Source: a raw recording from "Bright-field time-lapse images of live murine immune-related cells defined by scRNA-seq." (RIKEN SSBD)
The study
The depositors filmed single live mouse cells in bright field, then isolated each with an automated cell picker and profiled it by single-cell RNA sequencing, which gave its type. One set covers three cell lines (T cell, leukemia, hematopoietic progenitor), the other primary blood CD4+ T, CD8+ T and B cells.

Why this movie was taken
It is one of many recordings pairing a cell's appearance over time with its sequenced type; it was not chosen for a particular event. This cell was typed as hematopoietic progenitor line; the three lines were apparently imaged as a mixture (inferred from the file name). Greyscale transmitted light, Nikon Ti2-E, 20x objective, one focal plane, no reporter: brightness is optical contrast and depends on focus. 30 frames, 1 min apart, 0 to 29 min. The field is a 32 x 32 µm crop, enlarged 4x to 0.08 µm per pixel, with fixed contrast and no averaging. The crop appears re-centred on the cell in each frame (inferred), so travel cannot be measured. No treatment or stimulus is recorded; medium, temperature and substrate are unknown.

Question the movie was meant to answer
What do the outline, size and internal texture of a cell of this type look like in bright field, and do they change over 29 min?

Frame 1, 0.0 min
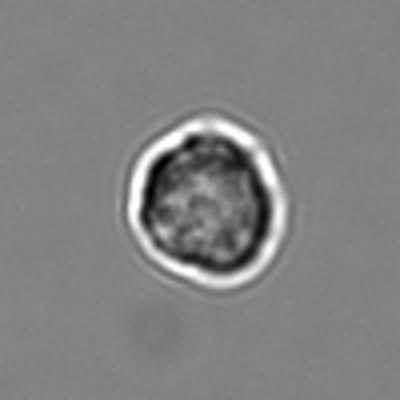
A single mouse hematopoietic progenitor-line cell, a cultured counterpart of the blood-forming cells that divide and can mature, sits apart from any neighbour. In such cells, a large nucleus usually fills much of the volume, with mitochondria and vesicles packed into the remaining cytoplasm. Beneath the membrane, an actomyosin cortex generates tension that rounds the cell, while local actin assembly or cortical weakening pushes out ruffles or blebs. Progenitors of this kind generally grow in suspension or loosely attached, so the outline reflects a balance between cortical tension and internal pressure more than adhesion.

With no stimulus recorded, the movie probes this resting balance: whether shape, size and internal texture hold or fluctuate over 29 minutes, in a cell whose type was later read from its RNA.

The cell now looks intact, about 10–12 µm across, with a sharp, continuous refractile edge. It is rounded but not spherical: shallow corners and slight indentations suggest a cortex under uneven tension, without an extended pseudopod or discrete bleb. The mottled interior fits an organelle-rich cytoplasm over or around a nucleus, although no nuclear boundary can be assigned with confidence. Nothing indicates division or death, but one frame cannot show whether the irregular outline is actively remodelling.

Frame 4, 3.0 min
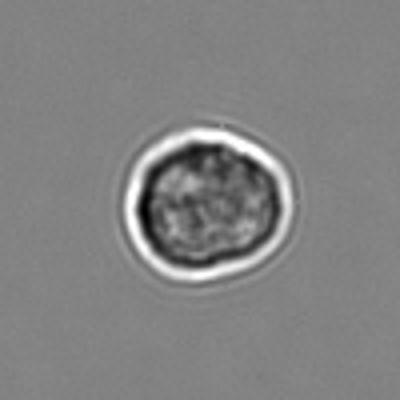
The cell is actively remodelling its outline, which answers the question left by the first frame: its corners and dents are transient. Within a minute it becomes more angular, with flattened sides meeting at blunt corners. It then rounds up, leaving a small notch in one edge, and by 3 min is a smoother oval with one shallow indentation. Its long axis has swung by roughly a right angle in that last minute: the oval of 2 min is drawn in along its length and widened across it. Its projected area stays within about 6%, so it is redistributing its contents rather than clearly swelling or shrinking.

Probably, actomyosin tension rises and relaxes in different patches of cortex, so incompressible cytoplasm bulges where the cortex yields. No bleb or lasting protrusion forms, and no front persists, arguing against sustained polarised crawling. Turning or rolling of an irregular, loosely held cell would also swing the axis, and the interior cannot decide between them, because its mottling at 3 min no longer matches that at 2 min. Organelle movement, rolling or a small focus shift could each account for that.

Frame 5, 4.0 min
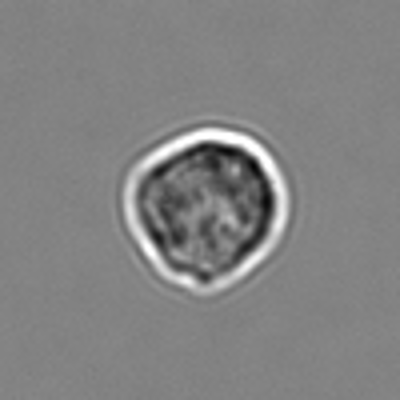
The progenitor has reversed its brief smoothing and become angular again, so the oval at 3 min was a passing state, not the start of lasting rounding. Within one minute its sides flatten and converge on a blunt corner, where a tiny point, roughly 1 µm across, sits beside a small notch. The cell is now less elongated along its former long axis and longer across it, with similar projected area, which again fits redistribution of contents at near-constant volume.

The point is probably a small actin-driven ruffle or membrane fold, formed where the cortex yields between two tenser flanks. It looks too sharp for a typical rounded bleb, and one frame cannot show whether it will grow into a leading edge or retract. Rolling could also have brought an existing corner into profile. The interior has reorganised too, its broad pale patches giving way to smaller dark spots, as organelle movement, rotation or a slight focus change could each produce.

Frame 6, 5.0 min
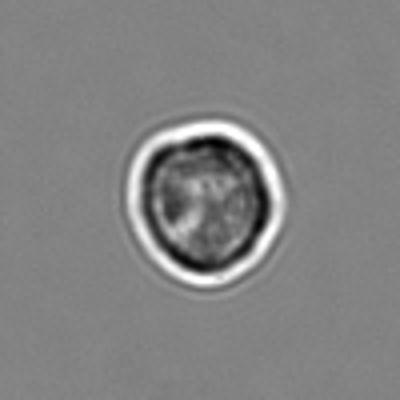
The progenitor has withdrawn the tiny point within a minute, leaving a smoothly rounded edge there, so the point did not seed a leading edge. If it was an actin ruffle or membrane fold, the cortex has probably pulled it back in or flattened it; rolling could also have carried it out of profile. Elsewhere the cortex still yields unevenly: a shallow dent now marks the opposite margin, and one flank beside the old point is slightly concave. Deformation thus appears in different places without a lasting front.

The cell is also slightly narrower, while its length is nearly unchanged. It may have become a little taller as its sides drew in, so this need not mean volume loss. The dark rim has thickened around most of the edge, which fits a rounder cell or a focus shift. The interior's small dark spots have given way to broad pale bands and one larger dark patch, so individual organelles cannot be followed across the minute.

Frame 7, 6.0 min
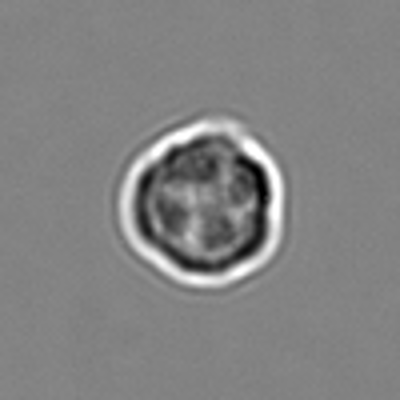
The progenitor is pushing out a new, low protrusion, this time on the margin that carried the dent a minute ago. A blunt cap about 2 µm wide bulges there, with a small notch at its shoulder. The cap's edge has weaker contrast than the rest of the rim, so it is probably a thin, organelle-poor ruffle or an early shallow bleb, although a bulge tilted out of the focal plane would look similar. Around it the cortex flattens into several facets; the flank that was concave has filled out, while another has drawn in slightly.

The cell has also regained width with little change in length, so the narrowing at 5 min was a fluctuation rather than lasting volume loss.

Inside, the dark patches and the pale bands between them stay recognisable as a set, turned together by roughly 15° in the plane of view. The cell body therefore probably swivelled a little this minute but did not tumble, since rolling would have carried this set out of view. A turn that small would not by itself make a cap, so local cortical remodelling is still the better explanation for it.

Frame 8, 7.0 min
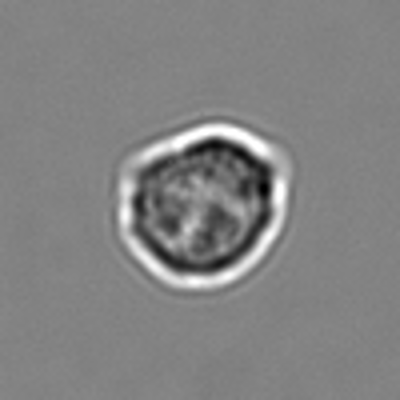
The progenitor has absorbed the low cap within a minute and now deforms at two other places, so the cap, like the earlier point, did not become a leading edge. Its shoulder notch has filled in, and a blunt corner with a continuous, high-contrast rim replaces it. New corners stand out on either side of it, roughly a quarter of the circumference apart or less, and the rim weakens at both, much as it did over the cap. They are probably thin ruffles or shallow bulges where the cortex yields between tenser, flatter flanks, though a tilted edge could look similar.

The cell lengthens by about 1.2 µm along an oblique axis through one of these corners and narrows by about 0.8 µm across it, while projected area rises only about 3%. That reciprocal change again fits redistribution of contents near constant volume. In the half away from the cap, the pale streak and its flanking dark patches keep roughly their places, weakening whole-cell rolling as the explanation. Near the former cap, broad dark patches give way to finer mottling, perhaps because organelles shifted as the cap flattened, or because local focus changed.

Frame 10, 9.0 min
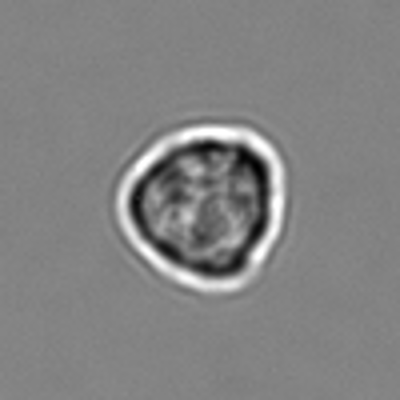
The progenitor crumples and then largely smooths out again, but this time one bulge outlasts a single minute. At 8 min two flanks have drawn inward, leaving a blunt corner between them. By 9 min most of the dents have filled and the cell is a rounded triangle, yet that corner remains as a broader lobe with a small notch at one shoulder. Probably the cortex contracted on both flanks, squeezing cytoplasm into the yielding patch between them, then relaxed unevenly. The lobe is still too brief and shallow to call a leading edge. The two weak-rimmed corners of 7 min had regained strong edge contrast by 8 min, so they too were transient.

Overall size barely changes. The interior pattern holds its place from 7 to 8 min while the flanks draw in, which favours local remodelling over whole-cell rolling for that step. By 9 min most of the mottling has reorganised; the pale streak near the lobe and the greyer patch beside it can still be paired, but have shifted by about 1 µm, so some turning or rolling cannot be excluded for the smoothing. At 9 min that patch looks like an oval about 3–4 µm long, perhaps part of the nucleus or a vacuole, or simply better focused.

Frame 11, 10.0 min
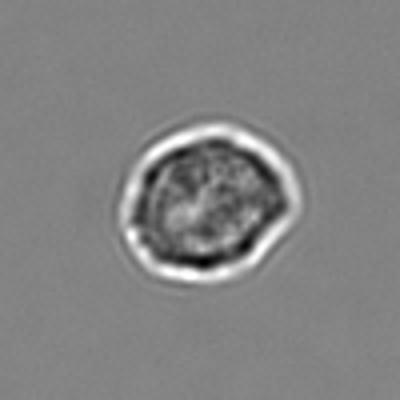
The progenitor has absorbed the lobe after about two minutes and bulges on the other side of the same flank, so the lobe was longer-lived than earlier bulges but still not a leading edge. The small notch at its shoulder has become part of a long, straight side ending in a blunt new corner. Probably the cortex tightened along that side, displacing cytoplasm into a more yielding patch beyond it. The cell is about 1 µm wider and slightly shorter, again without clear swelling.

The rim weakens at the new corner and along the opposite margin, where a faint pale line runs just inside the edge and ends near a small kink. The cell may be spreading thin or folding its membrane there, though tilt or focus could do the same. A central pale patch holds its place, arguing against the corner simply having rotated round. The grey oval has broken into fine mottling, so reading it as a vacuole now looks less likely.

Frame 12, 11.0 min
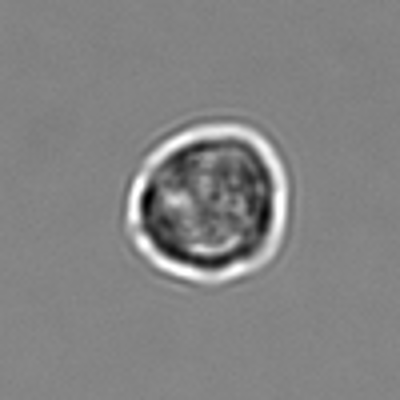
The progenitor has pulled in the blunt corner within a minute and rounded up, so this bulge too failed to become a leading edge. The long straight flank beside it now bows outward. Probably the cortex tightened around the corner while that flank relaxed, letting cytoplasm flow back into it. The cell is about 2 µm narrower with almost unchanged height in the image, so its projected area falls by about 7%. It may have become taller rather than lost volume, as at 5 min.

On the opposite margin the pale inner line is gone and most of the rim is sharp again, which suggests any thin spreading or fold there was brief. The small kink persists nearby, and a new shallow dent marks the rounded-out flank.

Inside, scattered pale patches near that dent give way to a crisp arc about 4 µm long, parallel to the edge. It could be a nuclear border or a membrane fold, or a refraction effect of the rounder shape.

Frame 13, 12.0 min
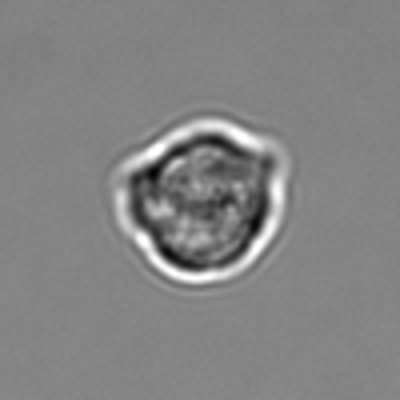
The progenitor has ended its brief rounding and pushes out two blunt shoulders at once, on nearly opposite sides, so rounding at 11 min was again a passing state. The cortex between them has flattened and drawn slightly inward on both sides of a rounded crown, while the far margin has smoothed into an even curve. Probably tension rose in those flanks and squeezed cytoplasm into the yielding shoulders. The rim weakens at both tips, as expected of a thin ruffle or shallow bulge, although tilt could contribute. The cell is about 1 µm wider and roughly half a micrometre taller in the image, regaining about 4% of projected area, which reverses much of the last minute's shrinkage and again argues against lasting volume loss.

The long inner arc has faded, and a shorter one appears beside the larger shoulder. It curves around the cell's interior rather than following the shoulder outward. That hints at a rounder, stiffer body, perhaps the nucleus, with softer cytoplasm deforming around it, but refraction remains possible.

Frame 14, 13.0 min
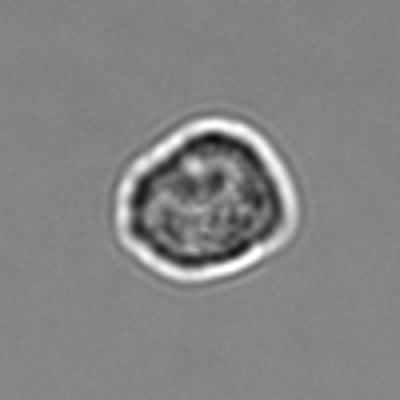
The progenitor has absorbed the smaller shoulder and bulges farther along the same side, so this one also failed to become a leading edge. The flank below the crown, drawn inward a minute ago, now bows smoothly outward into a broad, blunt corner, while the margin beyond that corner has flattened. Probably tension eased in the upper flank and rose in the lower one, driving cytoplasm into the yielding patch between them. On the opposite side, the larger shoulder has broadened and blunted as the dent beneath it filled. The two bulges have shifted around the margin in opposite senses, which simple in-plane turning would not produce, although tilting remains possible. The cell is about half a micrometre wider at unchanged height.

The short inner arc has been replaced by a compact pale spot near its former place, with two dark patches beside it. No rounded boundary persists, which weakens the earlier suggestion of a nuclear edge; organelle movement or refocusing could explain the change.

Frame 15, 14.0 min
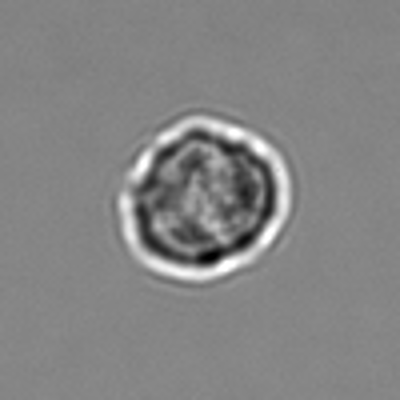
The progenitor trades its few large bulges for a rounder body with finer wrinkles. The broad corner below the crown has been drawn in within a minute, so it too failed to become a leading edge. The cell is about 1 µm narrower at unchanged height, which again could mean it has become taller rather than lost volume. The crown has sharpened to a blunt peak, and small dents 1–3 µm apart scallop the flanks beside it. Probably the cortex has tightened over much of the cell, leaving slack membrane to buckle into shallow folds; many small actin ruffles could look similar.

At the former larger shoulder, the rim is interrupted by a narrow notch, and its two edges are slightly offset. This is probably a membrane fold or a thin ruffle crossing the focal plane. No contents visibly escape, so it is not evidence of rupture.

The compact pale spot and its paired dark patches are gone, leaving no interior landmark that could separate cortical remodelling from rolling this minute.

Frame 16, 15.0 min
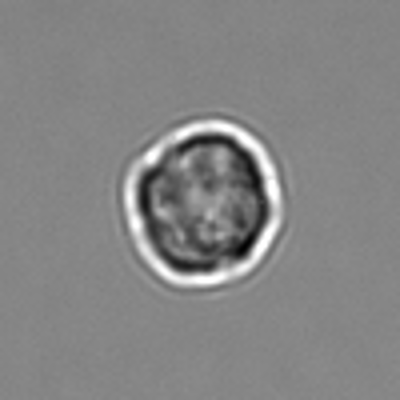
The progenitor has smoothed most of its fine wrinkles within a minute while drawing in further. The peaked crown is now a rounded dome and the scallops beside it have flattened, so those folds were shallow and quickly reversible. The cell is about another 1 µm narrower at nearly unchanged height, its second narrowing in a row. Smoothing during further contraction weakens the idea that contraction alone buckled slack membrane at 14 min; retracting ruffles fit better, unless the cell became taller and took up the slack. Volume loss is also possible, but earlier narrowing reversed.

The interrupted rim has closed, further arguing against rupture. A small step now marks the margin nearer the crown, either a new fold or the old one carried round by slight rolling. On the opposite side, the cortex has flattened into two facets around a blunt corner, so tension probably remains uneven. The interior has regrouped into small pale patches without a clear nuclear boundary.

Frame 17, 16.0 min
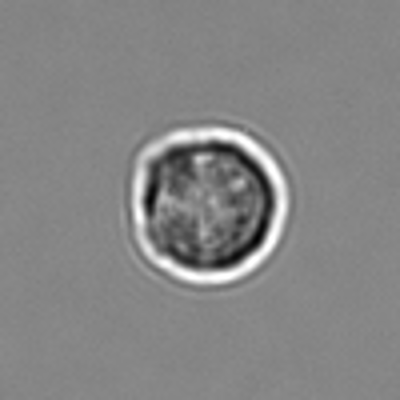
The progenitor keeps rounding up, now by shortening along its longer axis rather than narrowing again. The domed crown has flattened and the cell is roughly 0.8 µm shorter at nearly unchanged width, making its outline almost circular. Projected area has now fallen for three successive intervals, a longer trend than the earlier one-minute contractions. Probably cortical tension has become higher or more even, and the cell has grown taller; gradual water loss would also shrink the silhouette, and height is not measured here.

Rounding is uneven. On one side the facets and blunt corner have merged into a smooth arc, but the opposite flank stays rather straight between two low shoulders with weaker rims, one ending in a small step. Those are probably remaining ruffles or shallow folds, although slight tilt could contribute. The step near the crown has smoothed away.

Fine mottling and small dark spots replace the broader patches inside, with no condensed chromosome plate visible to suggest mitotic rounding.

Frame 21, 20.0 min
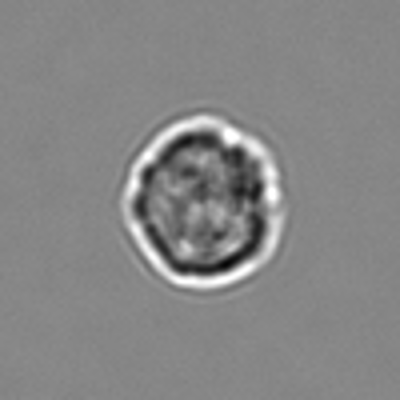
The progenitor has ended its rounding and spread back out, so the shrinking up to 16 min was reversible and probably not lasting water loss. The change begins with shape rather than size: at 17 min blunt corners at two opposite ends stretch the cell obliquely by about 0.8 µm while it narrows across, and by 18 min these have been drawn in to leave a smooth oval with one shallow dent. By 19 min it is a broad polygon with a compact notch near the crown. In the last minute it lengthens by about 1 µm while narrowing by about half as much, and its projected area is now roughly 8% above that at 16 min. Probably cortical tension fell or became uneven again, and the cell flattened somewhat, since a larger silhouette need not mean swelling.

At 20 min one flank beside the crown is crumpled: its rim is thin and beaded, weakening at one point, with dark granular material just inside. This fits a cluster of small ruffles or membrane folds, with organelles or fold shadows beneath. Nothing visibly leaks out.

An arc parallel to the edge appears at 17 min but does not persist as a clear boundary, so a nuclear border remains unproven.

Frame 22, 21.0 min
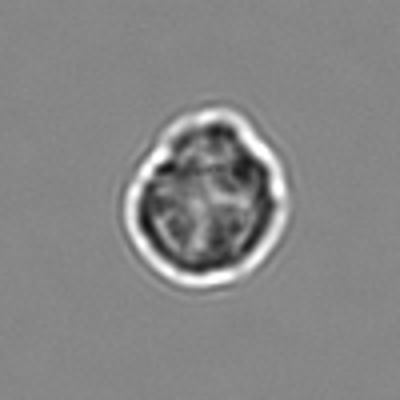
The progenitor now squeezes its crown into a broad lobe, the most clearly set-off bulge in several minutes. The lobe is about 6–7 µm across at its base, and the cortex dips inward on both sides of it, while the rest of the body has rounded from facets into a smooth curve. Probably a partial ring of higher tension at those shoulders displaced cytoplasm into a yielding cap. The lobe's mottled interior suggests that organelles entered it, unlike a clear, fresh bleb. A faint, beaded dark line crosses its base between two dark patches, perhaps a cortical or membrane fold, or overlapping refraction from the dents.

The crumpled flank has largely smoothed, leaving one small step, so its ruffles or folds were brief. The cell is about half a micrometre longer and barely a quarter wider, with projected area up only about 1%, so the lobe formed by displacing contents rather than by swelling. The shallow, lopsided waist does not establish division, and one frame cannot show whether the lobe will persist as a leading edge.

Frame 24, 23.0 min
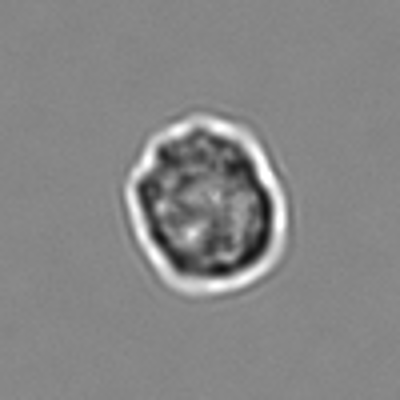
The progenitor broadens its crown lobe instead of extending it. The bulge persists for two minutes, but lower and less set off, so it resembles the 8–9 min lobe more than an advancing leading edge. At 22 min, the rim along one flank of the lobe gives way over about 3 µm, leaving only a faint edge beside a bright notch. By 23 min, a continuous rim has returned and that flank is fuller. Probably a thin ruffle or shallow bleb opened where the cortex yielded, then filled with cytoplasm as the cortex firmed up; tilt could also have weakened the edge. No contents visibly escape.

The waist grows shallower and the beaded line across it is gone, further weakening a division reading. Overall size barely changes, while one lower flank straightens. In the rear half, a pale spot and a neighbouring pale band keep roughly their places from 22 to 23 min, favouring local cortical remodelling over rolling.

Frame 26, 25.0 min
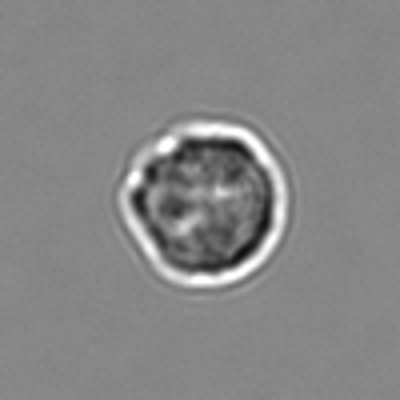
The progenitor takes its crown lobe back into a rounded body, so the lobe ends after roughly three minutes without becoming a leading edge. At 24 min the waist on one side has filled and the lobe has become a flat crown with one blunt shoulder, while the opposite margin comes to a blunt point. By 25 min both have rounded off. The cell is about 1 µm shorter overall; it narrows first, then widens, so cytoplasm was probably pushed back into the body as cortical tension evened out.

Where the shoulder withdrew, a low cap now bulges between two bright notches about 3–4 µm apart. Its weak rim resembles the brief opening at 22 min and suggests a thin ruffle or shallow bleb held between firmer patches of cortex, although tilt could look similar.

Inside, a dark spot and the pale streak beside it keep roughly their places from 24 to 25 min, again favouring local remodelling over rolling.

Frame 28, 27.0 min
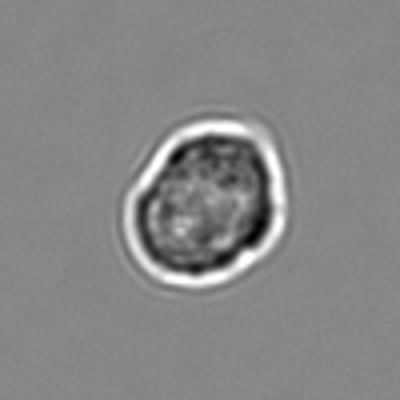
The progenitor has withdrawn the low cap within a minute, and its cortex then flattens the same margin into a long, straight flank. The cap therefore fits a brief ruffle or shallow bleb, and again no leading edge forms. At 26 min the cell is a slightly narrower oval with a blunt crown and a small notch low on the cap-bearing side. By 27 min that notch has filled into a smooth, outward-bowed margin, while a new notch marks the opposite lower flank beside a blunt corner. The cell is now drawn out obliquely, nearly 2 µm longer along the line from that bowed margin to a new corner beside the crown and about 0.7 µm narrower across it. Probably tension rose in the old cap's flank and near the new notch, displacing cytoplasm into the two yielding ends. Projected area dips about 5% at 26 min and recovers. The rim also weakens at the new corner, perhaps another thin ruffle or a tilted edge.

A pale patch in the lower half, and much of the mottling around it, keep their places throughout, so the cell elongated without turning, which favours local remodelling over rolling. Faint arcs parallel to the far edge at 26 min are less distinct a minute later, so they could be refraction rather than a nuclear border.

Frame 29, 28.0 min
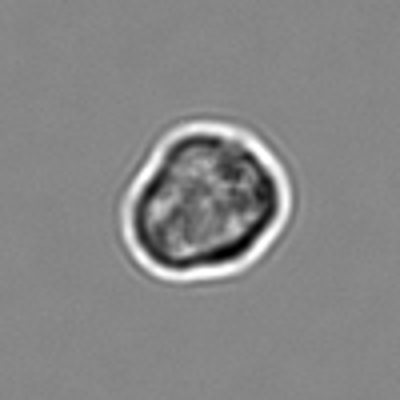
The progenitor draws in its weak-rimmed corner beside the crown and bulges lower on that side, becoming roughly 0.6 µm wider and shorter by a similar amount. The corner therefore also fails to become a leading edge, and the reciprocal change again fits cytoplasm redistributing near constant volume. The lower notch opens into a long, shallowly concave flank, while the straight flank on the opposite side persists and dips slightly. Probably tension along these two flanks squeezes contents into the domed crown and the fuller side, where the cortex yields.

Near the withdrawn corner, the dark inner edge is interrupted over about 1 µm, with a dark patch just inside, although the outer bright rim continues past it. This is probably a membrane fold or flattened ruffle rather than rupture, but tilt could look similar.

The pale patch in the lower half has broken up, and the mottling has regrouped. Without that landmark, some rolling cannot be excluded this minute.

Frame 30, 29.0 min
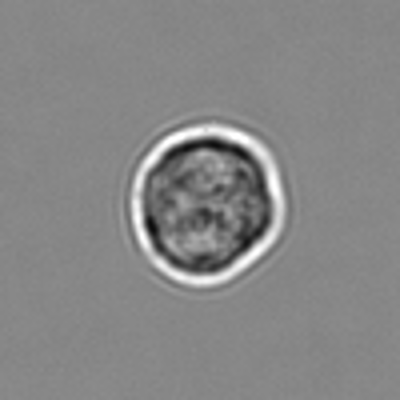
The progenitor rounds up again in the final minute, filling both inward-drawn flanks. The concave flank beside the crown now bows outward and the dip opposite has smoothed. Only a straight lower flank, meeting a blunt corner below a faint dent, still suggests uneven tension. The cell is about 1.2 µm narrower and only slightly longer, so its silhouette shrinks by about 4–6%. Probably cortical tension evened out and the cell became taller, although height is unmeasured. The interrupted inner edge has closed, favouring a brief fold over rupture. Finer mottling replaces the earlier patches, so rolling or refocusing cannot be excluded.

Over 29 minutes, this cell repeatedly changes outline within a minute or a few, with modest, reversible changes in projected size and no lasting front, division or visible sign of death. Its texture changes too, but no organelle or nuclear boundary can be followed reliably. The actomyosin explanation fits these fluctuations but remains inferred, and one cell cannot show that they typify the line.

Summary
A rounded progenitor's outline reflects cortical tension balanced against internal pressure. Probably, actomyosin tightens some patches of cortex and displaces cytoplasm into more yielding ones; no reporter tests this here. From 0 to 13 min the cell alternates between angular and rounder forms. Its points, caps and shoulders usually disappear within a minute, although a lobe near 8–9 min lasts about two. It then rounds up, with finer wrinkles at 14 min and a nearly circular silhouette about a tenth smaller by 16 min. By 20 min it has spread back out, so that shrinkage was reversible. At 21 min the cortex dips inward on both sides of the crown, setting off a lobe that broadens by 23 min and is gone by 25 min. At 27 min the cell is drawn out obliquely, before it rounds again at 29 min, leaving one straight flank. It shows no lasting front, division or visible sign of death.

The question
This cell has a refractile outline, continuous apart from brief local weakening, rounded to bluntly polygonal and roughly 10–12 µm across, with a mottled interior. Its outline clearly changes: compare the broad, cornered form at 13 min, the lobed form at 21 min and the near-round form at 29 min. Projected area fluctuates within about 7% of its mean, notably between 13, 16 and 20 min, without steady growth or shrinkage; volume is not measured. Texture also changes, but focus and rolling prevent its assignment to organelles or nucleus. The movie answers the question clearly for outline, partly for size and texture.

Other cells of the dataset put this in context. A leukemia-line cell stays almost circular throughout, so re-centring and focus alone need not produce such deformation. Two other progenitor cells change more, at times spreading thin margins, and a T-cell-line cell deforms about as much as this one. So few cells cannot define a type, and outline motion alone does not separate this progenitor from a T-line cell.

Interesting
1. The crown bulges repeatedly, and its lobe at 21–23 min outlasts most others. The rim on one side of it weakens at 22, 24 and 25 min, while the mottled interior largely keeps its orientation from 22 to 27 min, so much the same cortical patch probably yielded each time. This could mark a persistently soft patch or weak polarity. Confidence is moderate for these minutes and low elsewhere, where the interior often cannot be matched and rolling is uncontrolled. Fluorescent myosin and F-actin, with a surface bead to track orientation, would test it.

2. The edge weakens locally many times, most clearly at 7, 12, 14, 22 and 24–25 min, then re-forms; at 28 min only its inner dark border breaks. These could be actin ruffles, membrane folds or shallow blebs. In other cells a bleb expands in about 10–30 s and retracts over 1–2 min [PMC4632591], which suits these lifetimes, but one frame a minute would miss much of each cycle. I am fairly sure the events are brief, but unsure of their type. Fast three-dimensional imaging of membrane and actin would separate them: ruffles should contain actin from the start, whereas blebs start without filamentous actin and acquire a cortex later [PMC3989058]. Arp2/3 or myosin inhibition would add a functional test.

3. The silhouette shrinks by about 10% over 13–16 min and regains most of that by 20 min. This could be rounding under higher tension or transient volume loss. Reversibility is well supported, the cause uncertain. Confocal volume measurement, with and without myosin inhibition, would decide.

